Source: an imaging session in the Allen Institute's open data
# At the top of visual cortex, different kinds of picture drive different cells

A mouse runs for five minutes in front of a grey screen, and the uppermost excitatory cells of its primary visual cortex do almost nothing. About three in a thousand are active at any moment. Then photographs appear, and more than one in ten are active. When the photographs give way to a film, those cells largely fall quiet and others take over. Small spots call up a third set, and drifting stripes two more, depending on how much of the screen they cover.

When the mouse stands still, something else appears. The mesh of axons and dendrites around the cells begins to flash every few seconds, about as brightly as it responds to a patch of stripes. The cell bodies embedded in it hardly respond.

All of this comes from one hour in one mouse. It suggests that the first tier of pyramidal cells under the cortical surface is a strict filter: much activity passes around these cells, and each turns very little of it into strong firing.

## The tissue and the experiment

Layer 1 of the cortex is mostly neuropil, the mesh of fine processes in which axons from the thalamus, from other cortical areas and from local cells meet the tips of pyramidal dendrites. Directly beneath it begin the pyramidal cells of layer 2/3, which pass visual signals to deeper layers and to other areas. Electrode recordings show that they have the lowest firing rates of any layer in mouse visual cortex (Senzai et al., 2019, Neuron).

This session, from the Allen Institute's V1 Deep Dive, straddles that border. A four-month-old male mouse expressed the calcium indicator GCaMP6s in its excitatory neurons. Six planes, nominally 50 to 130 micrometres deep, were each imaged about six times a second. Many cells appeared in more than one plane, and the 914 outlines came down to 588 distinct cells. Only 66 belonged to the upper three planes. Responses below are percentage rises in fluorescence. A cell counts as "active" during a clear calcium transient, typically one peaking above about 60%. Isolated spikes probably go unseen.

The mouse had no task. It was head-fixed, free to run, and ran for 69% of the hour. It saw blocks of full-screen drifting gratings, the same gratings confined to a patch, scattered light and dark spots, photographs, a repeating two-minute film and plain grey. Spots and photographs changed three times a second. Of the 588 cells, 145 were tuned to full-screen gratings and 241 to the patch, 205 had a receptive field that spots could map, and 328 followed the film repeatably.

## 1. Without a picture, the cells are nearly silent

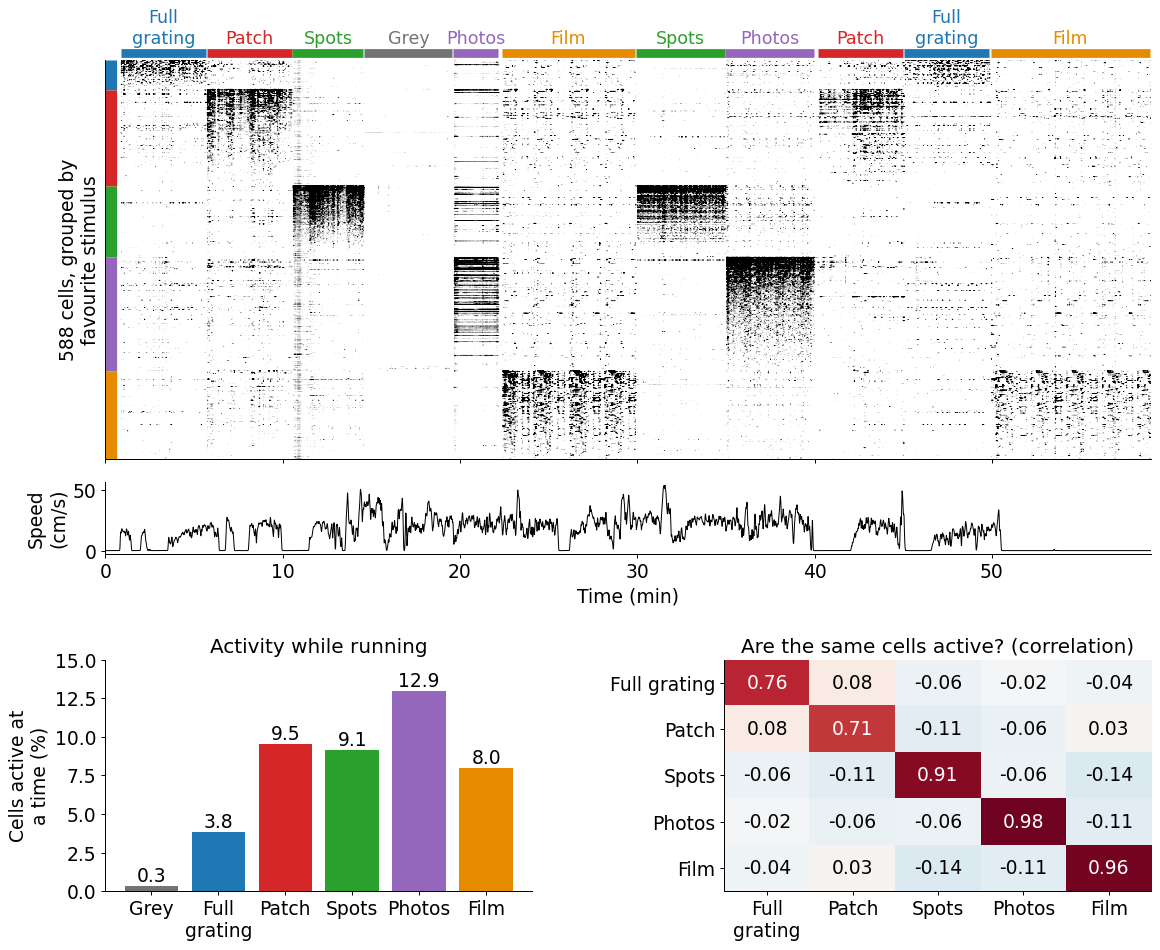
The upper panel shows every cell across the hour, sorted by favourite stimulus, with dark marks for activity. The white gap between minutes 15 and 20 is the grey screen. The mouse ran through 96% of it, at an average of 25 cm/s, yet only 0.3% of cells were active at a time. During running with a stimulus, the figure was 3.8% for full-screen gratings and 8 to 13% for everything else. Fewer than one cell in ten produced any transient while the mouse ran on grey, and a handful accounted for much of the active time.

Faster running did not raise this activity. Low arousal does not explain the silence either: gratings and the film kept 3 to 6% of cells active even when the mouse stood still with an equally small or smaller pupil.

The cells also let the end of a stimulus pass unmarked. Only five reliably increased their activity when a grating vanished. When the first blocks of spots and photographs ended, the population signal fell to the grey level within two seconds, without a rebound.

The likely explanation is that these cells sit far below the threshold for sustained firing, and that the signals accompanying locomotion cannot close the gap without visual input. This agrees with the finding that running has little effect on excitatory cells in darkness (Pakan et al., 2016, eLife).

## 2. Five kinds of stimulus recruit five largely different sets of cells

Within each kind of stimulus, the busiest tenth of the cells supplied 47 to 76% of the summed activity. Which cells these were was stable. Across cells, average activity in two blocks of gratings or spots, 20 to 45 minutes apart, correlated at 0.71 to 0.91. Repeats within a single block gave 0.98 for photographs and 0.96 for the film. Between different kinds of stimulus, the correlations lay between −0.14 and 0.08. Fully 81% of cells kept the same favourite among the five, against 22% expected by chance. The mouse was running in all these comparisons, and the return of the same cells late in the hour argues against slow drift as the cause.

Content mattered as well as kind. The film's first minute correlated with its second at only 0.4, and an early loop of twelve photographs with a later series of 118 at 0.5, although two halves of that series, with different pictures, agreed at 0.95.

The cells that preferred spots show the division most sharply. The 59 most active in the first block of spots all had mappable receptive fields. Twenty minutes later, with mostly new spot patterns, their fluorescence averaged 113% above baseline. It averaged 37% during the loop of photographs, 16% during the longer series and only 3 to 4% during gratings or the film. These cells respond vigorously to a small isolated square, and only sporadically to a moving scene covering the same place: about one in five had a moment in the film that drove it strongly.

The sets were intermingled. Close neighbours shared a favourite in 21% of pairs, no more than chance. Nor were the sets exclusive. The busiest cells for different stimuli overlapped only somewhat less than random draws would, and weak responses were more widely shared than strong ones. There is no evidence here for five cell types.

A more probable mechanism is a high threshold acting on varied tuning for size, shape and speed, so that each kind of stimulus lifts a different small minority into strong firing. Whatever the cause, a cell's vigour under gratings said almost nothing about its vigour under natural scenes.

## 3. Filling the screen shuts down most patch cells

A full-screen grating contains everything the patch contains, yet during running it activated fewer than half as many cells at a time. The median patch-tuned cell then gave only 10% of its patch response when its best grating filled the screen, and 73% of these cells lost more than half.

This is surround suppression, and it is unequal among cells. Of the patch-tuned cells, 95 were also tuned to the full screen, more than the 59 expected by chance, and the whole group kept half its summed response. About half of the cells tuned to the full screen lost most of their response when the grating shrank. Some of these may simply have had receptive fields at the edge of the patch. Enlarging a stimulus therefore changes which cells carry it, as well as how many.

Other work attributes much of this suppression to somatostatin interneurons, which pool excitation over a wide area and inhibit pyramidal cells (Adesnik et al., 2012, Nature). Interneurons were not labelled here.

Yet the full screen affected the animal more. It made the running mouse slow briefly by 3.8 cm/s, about a quarter of its speed, within a second. The patch caused no slowing on average.

## 4. Running amplifies responses, probably more for the patch

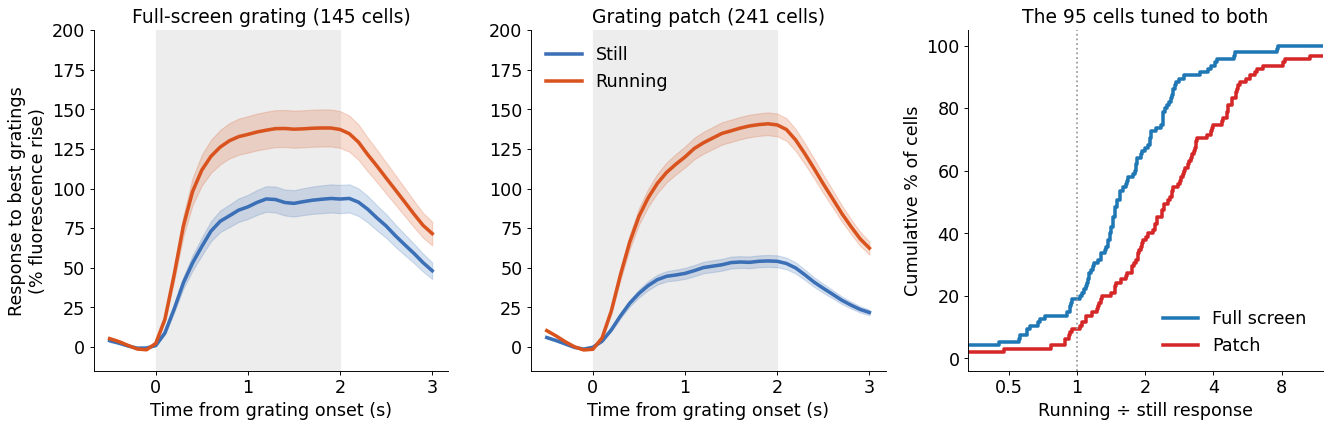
The mouse both ran and rested in all four grating blocks, so each cell can be compared with itself. Running multiplied responses to the cells' best patch gratings by 2.5 (95% interval 1.8 to 3.6). For full-screen gratings the factor was 1.5 (1.4 to 1.9). The increase was nearly universal for the patch, where 93% of tuned cells responded more and 66% more than doubled. For the full screen, 79% responded more and 31% more than doubled.

The difference also held within cells. In the 95 tuned to both sizes, the factors were 2.3 and 1.6. It appeared both early and late in the hour, at matched running speeds, at similar eye positions, and after stricter removal of stray neuropil light.

Two things limit the conclusion. The mouse changed state only a few times, and against the strictest chance comparison the difference between sizes is borderline (p between 0.05 and 0.1). Also, the rise from baseline averaged over all cells and all gratings grew about equally for the two sizes, by 2.3 and 2.4 times, as did the neuropil signal. The preference for small stimuli is clearest in the tuned responses of cell bodies.

Its direction is nevertheless unexpected. In deeper layers, running weakens surround suppression and favours large stimuli (Ayaz et al., 2013, Current Biology). A possible explanation comes from Dipoppa et al. (2018, Neuron). They found that running boosts the responses of somatostatin cells to large stimuli, and the responses of VIP interneurons, which inhibit somatostatin cells, to small ones. A patch would then gain excitation and relief from inhibition together, while a full screen would gain excitation and extra inhibition. That this balance governs the top of layer 2/3 is a guess.

## 5. At rest, the neuropil bursts and the cell bodies barely follow

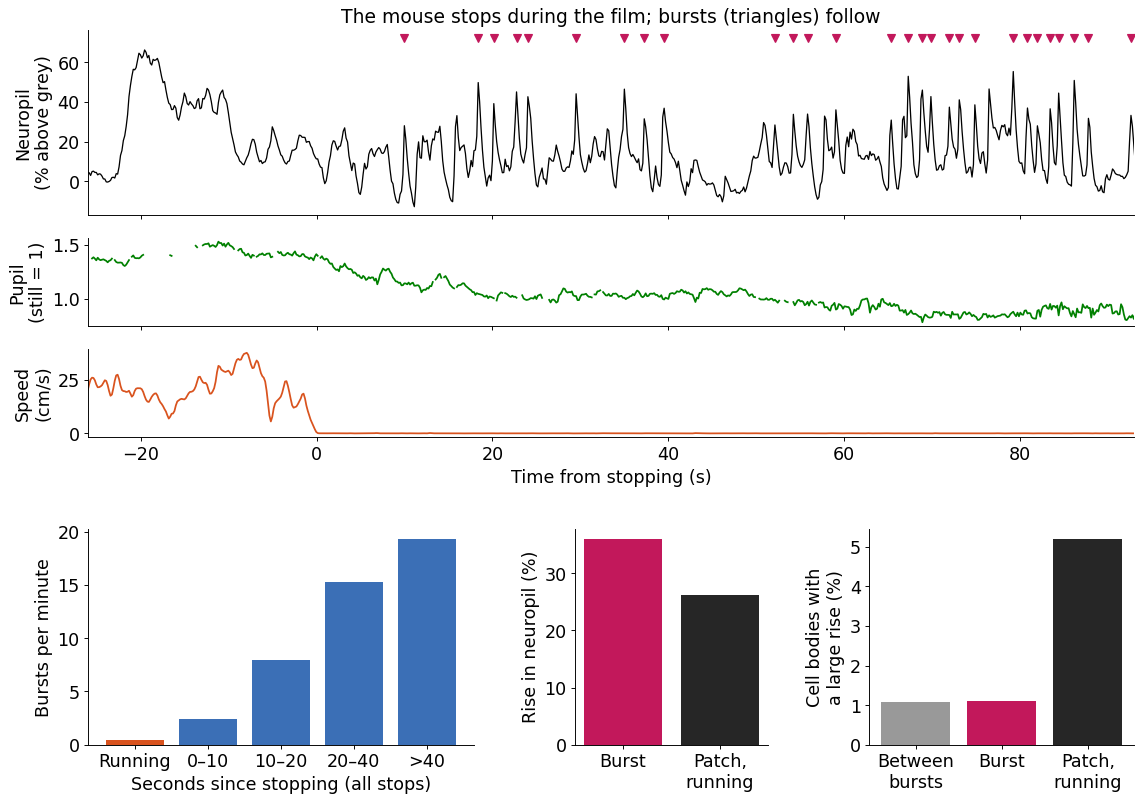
During 18 minutes of stillness, the neuropil produced 275 sharp bursts, each standing at least 20% of baseline above the surrounding signal. That is 15 a minute, against 0.4 a minute during running. A typical burst raised fluorescence by 35%, lasted about 0.4 seconds at half height, and followed the previous one by about two seconds. It appeared in all six planes and across the whole field, with the wheel motionless, which is hard to explain by movement of the brain. Bursts occurred under gratings, spots and film, and twice in a short pause on grey. Their timing did not repeat from one viewing of the film to the next, so it is probably set within the brain.

The average burst, at 36%, was comparable to the neuropil's response to a patch during running, 26% at onset and about 31% at its plateau. But the patch produced a large rise in 5.2% of cell bodies. A burst did so in 1.1%, the same as in the intervals between bursts. Even the 18 largest bursts recruited only 2 to 3%. Cell bodies did show a small flicker as brief as the burst itself. Stray neuropil light could account for it, and for the faint stripe near minute 11 in the first figure, although single spikes could be hidden within it.

So excitatory axons or dendrites throughout this tissue can be strongly and synchronously active while the local cell bodies barely change their activity. One plausible source is deeper pyramidal cells, whose dendrites and axons rise through these planes. Inhibition arriving with each burst could hold the superficial cells below threshold. Visual cortex in immobile mice shows episodes of a 3 to 6 Hz rhythm that is strongest in layer 4 (Senzai et al., 2019). The bursts might be a blurred view of such episodes, but the imaging was too slow to tell.

There is a less benign possibility. Some mouse lines expressing this family of indicators have brief epileptiform events, which can also appear mainly in neuropil (Steinmetz et al., 2017, eNeuro). Those events were mostly seen in a different genotype and were usually absent from visual cortex. That favours an ordinary resting rhythm here, but only an electrical recording could settle it.

## 6. The circuit leaves rest quickly and returns to it slowly

Bursts did not begin when the legs stopped. Across ten long stops, the first came after a median of 15 seconds. The rate climbed from 2 a minute in the first ten seconds to 19 a minute after forty, while the pupil narrowed. Within periods of stillness, bursts were eight times more frequent in the quarter of time with the smallest pupil than in the quarter with the largest.

The reverse change was abrupt. Across nine starts from long rest, there were 12 bursts in the final five seconds before movement and almost none in the ten seconds after. Neither the average activity of the cells nor the pupil gave a consistent warning. The pupil widened by 20% in the first half second of movement and by 40% within three seconds.

The cells also followed the film less well at rest. For the same scenes, film-following cells responded about twice as strongly during running. Their agreement between viewings was 0.81 during running and 0.41 at rest. These resting viewings came at the end of the hour, when the gaze wandered and the eyelids appeared to droop, so part of the loss may arise at the eye.

State nevertheless seems to matter more than elapsed time. During a 38-second rest in mid-session, with the eye open, responses fell to about 60% of their early running level. In the last half minute of running they still reached nearly 90%. Midway through the final rest, the mouse twitched the wheel by about 3 cm and its pupil widened by more than half. For several seconds 9 to 13% of cells were active, depending on how strictly neuropil light is removed. The same scene activated 4 to 5% in the other resting viewings and 7 to 10% during running. On this single occasion, arousal seems to have restored the response without sustained locomotion. Neuromodulators such as noradrenaline or acetylcholine, released quickly and waning slowly in their effects, would fit the fast exit from rest and the slow return. Neither was measured.

## 7. Cells that faded under repetition returned twice when the eye moved

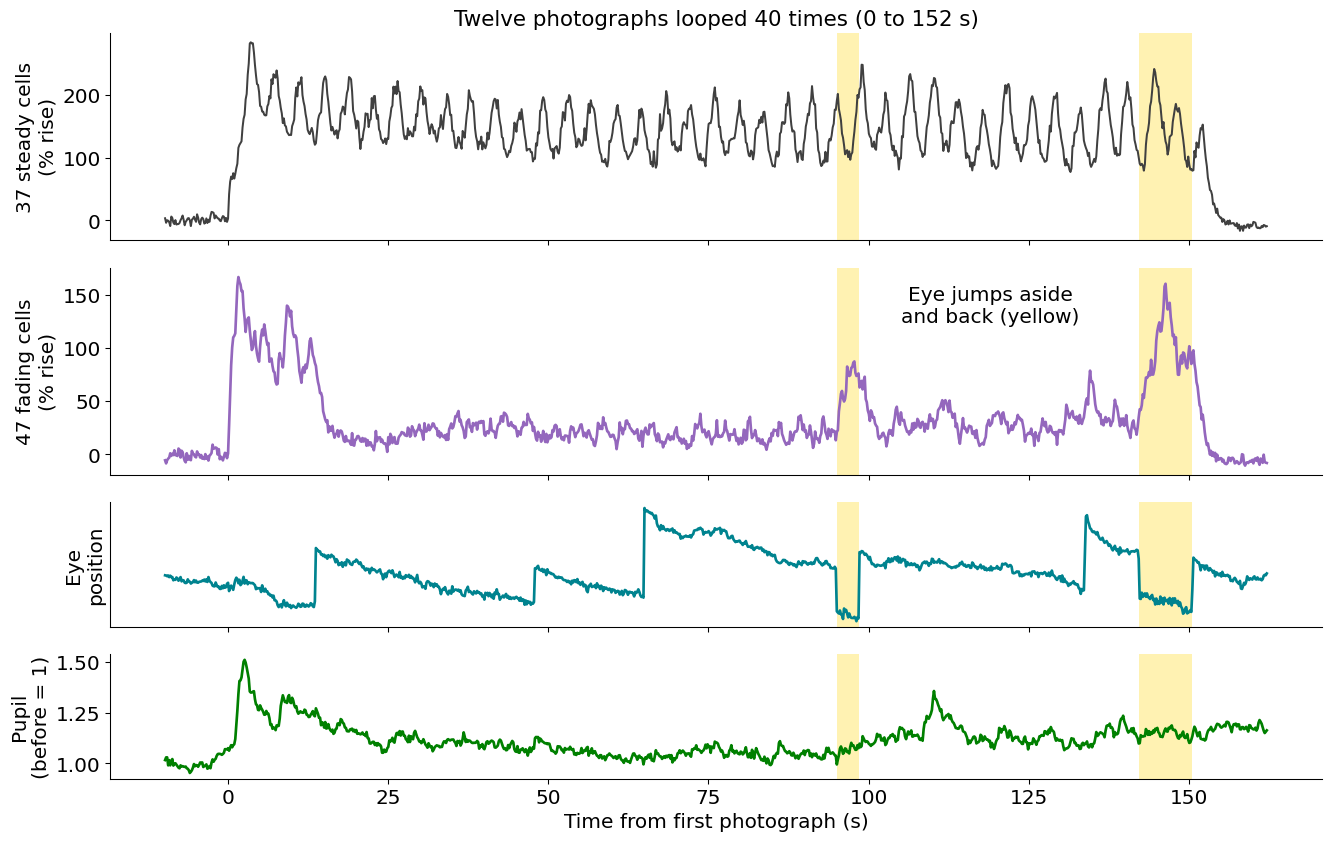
After the long grey period, twelve photographs were shown in a fixed loop, 40 times over. The mouse halted within about a second, and its pupil widened by half. About 16% of cells were active at a time for the first four loops (15 seconds), and about 10% afterwards.

The decline was very uneven. Of 126 strongly driven cells, 37 held steady, with responses easing only from 187% to 145%. Another 47 faded from 85% to 19%. The rest lay in between.

This looks like ordinary adaptation, but the fading cells came back twice while the pictures went on unchanged. Both times, the eye had just jumped in the same direction. It stayed there for three seconds on the first occasion and eight on the second, and the cells' responses climbed to 71% and 105%. When the eye jumped back, they subsided. In the second episode, 44 of the 47 cells at least doubled their activity. The steady cells hardly changed. The opening response also ended with a jump in that return direction, as the pupil narrowed, so the fading itself may reflect gaze or waning arousal.

Pupil size is a poor explanation for the revivals, because a larger dilation between them lifted the fading cells only to 35%. Eye position alone is insufficient too. Slow drift twice brought the eye close to where it had been during the opening loops, and the cells stayed weak. Nor is the link with jumps tidy. One jump the opposite way brought a brief rise, and four in the reviving direction during the later series of photographs had no consistent effect.

One guess is that repetition weakens only the particular inputs in use, so that a sudden shift of the image on the retina reaches fresh ones. Another is that the eye movement marks a brief change of attention. Two episodes cannot decide between them. They do show that these cells had not been exhausted, since they could still match their opening response after more than two minutes of repetition.

## What this adds up to

In this mouse, strong firing at the top of layer 2/3 required the right visual pattern. Running on its own did not produce it, and large bursts in the surrounding neuropil rarely did. Given the right pattern, the state of the animal scaled the response by one and a half to two and a half times, and for some cells the recent history of the image and the eye may matter as much.

Because cells were identified partly by their activity, wholly silent ones are missing, and the true population is probably sparser still. Whether this selectivity is special to the border with layer 1 remains open. Within the thin slab imaged here it changed little: 39% of the uppermost cells and 43% of the deepest were tuned to the patch.

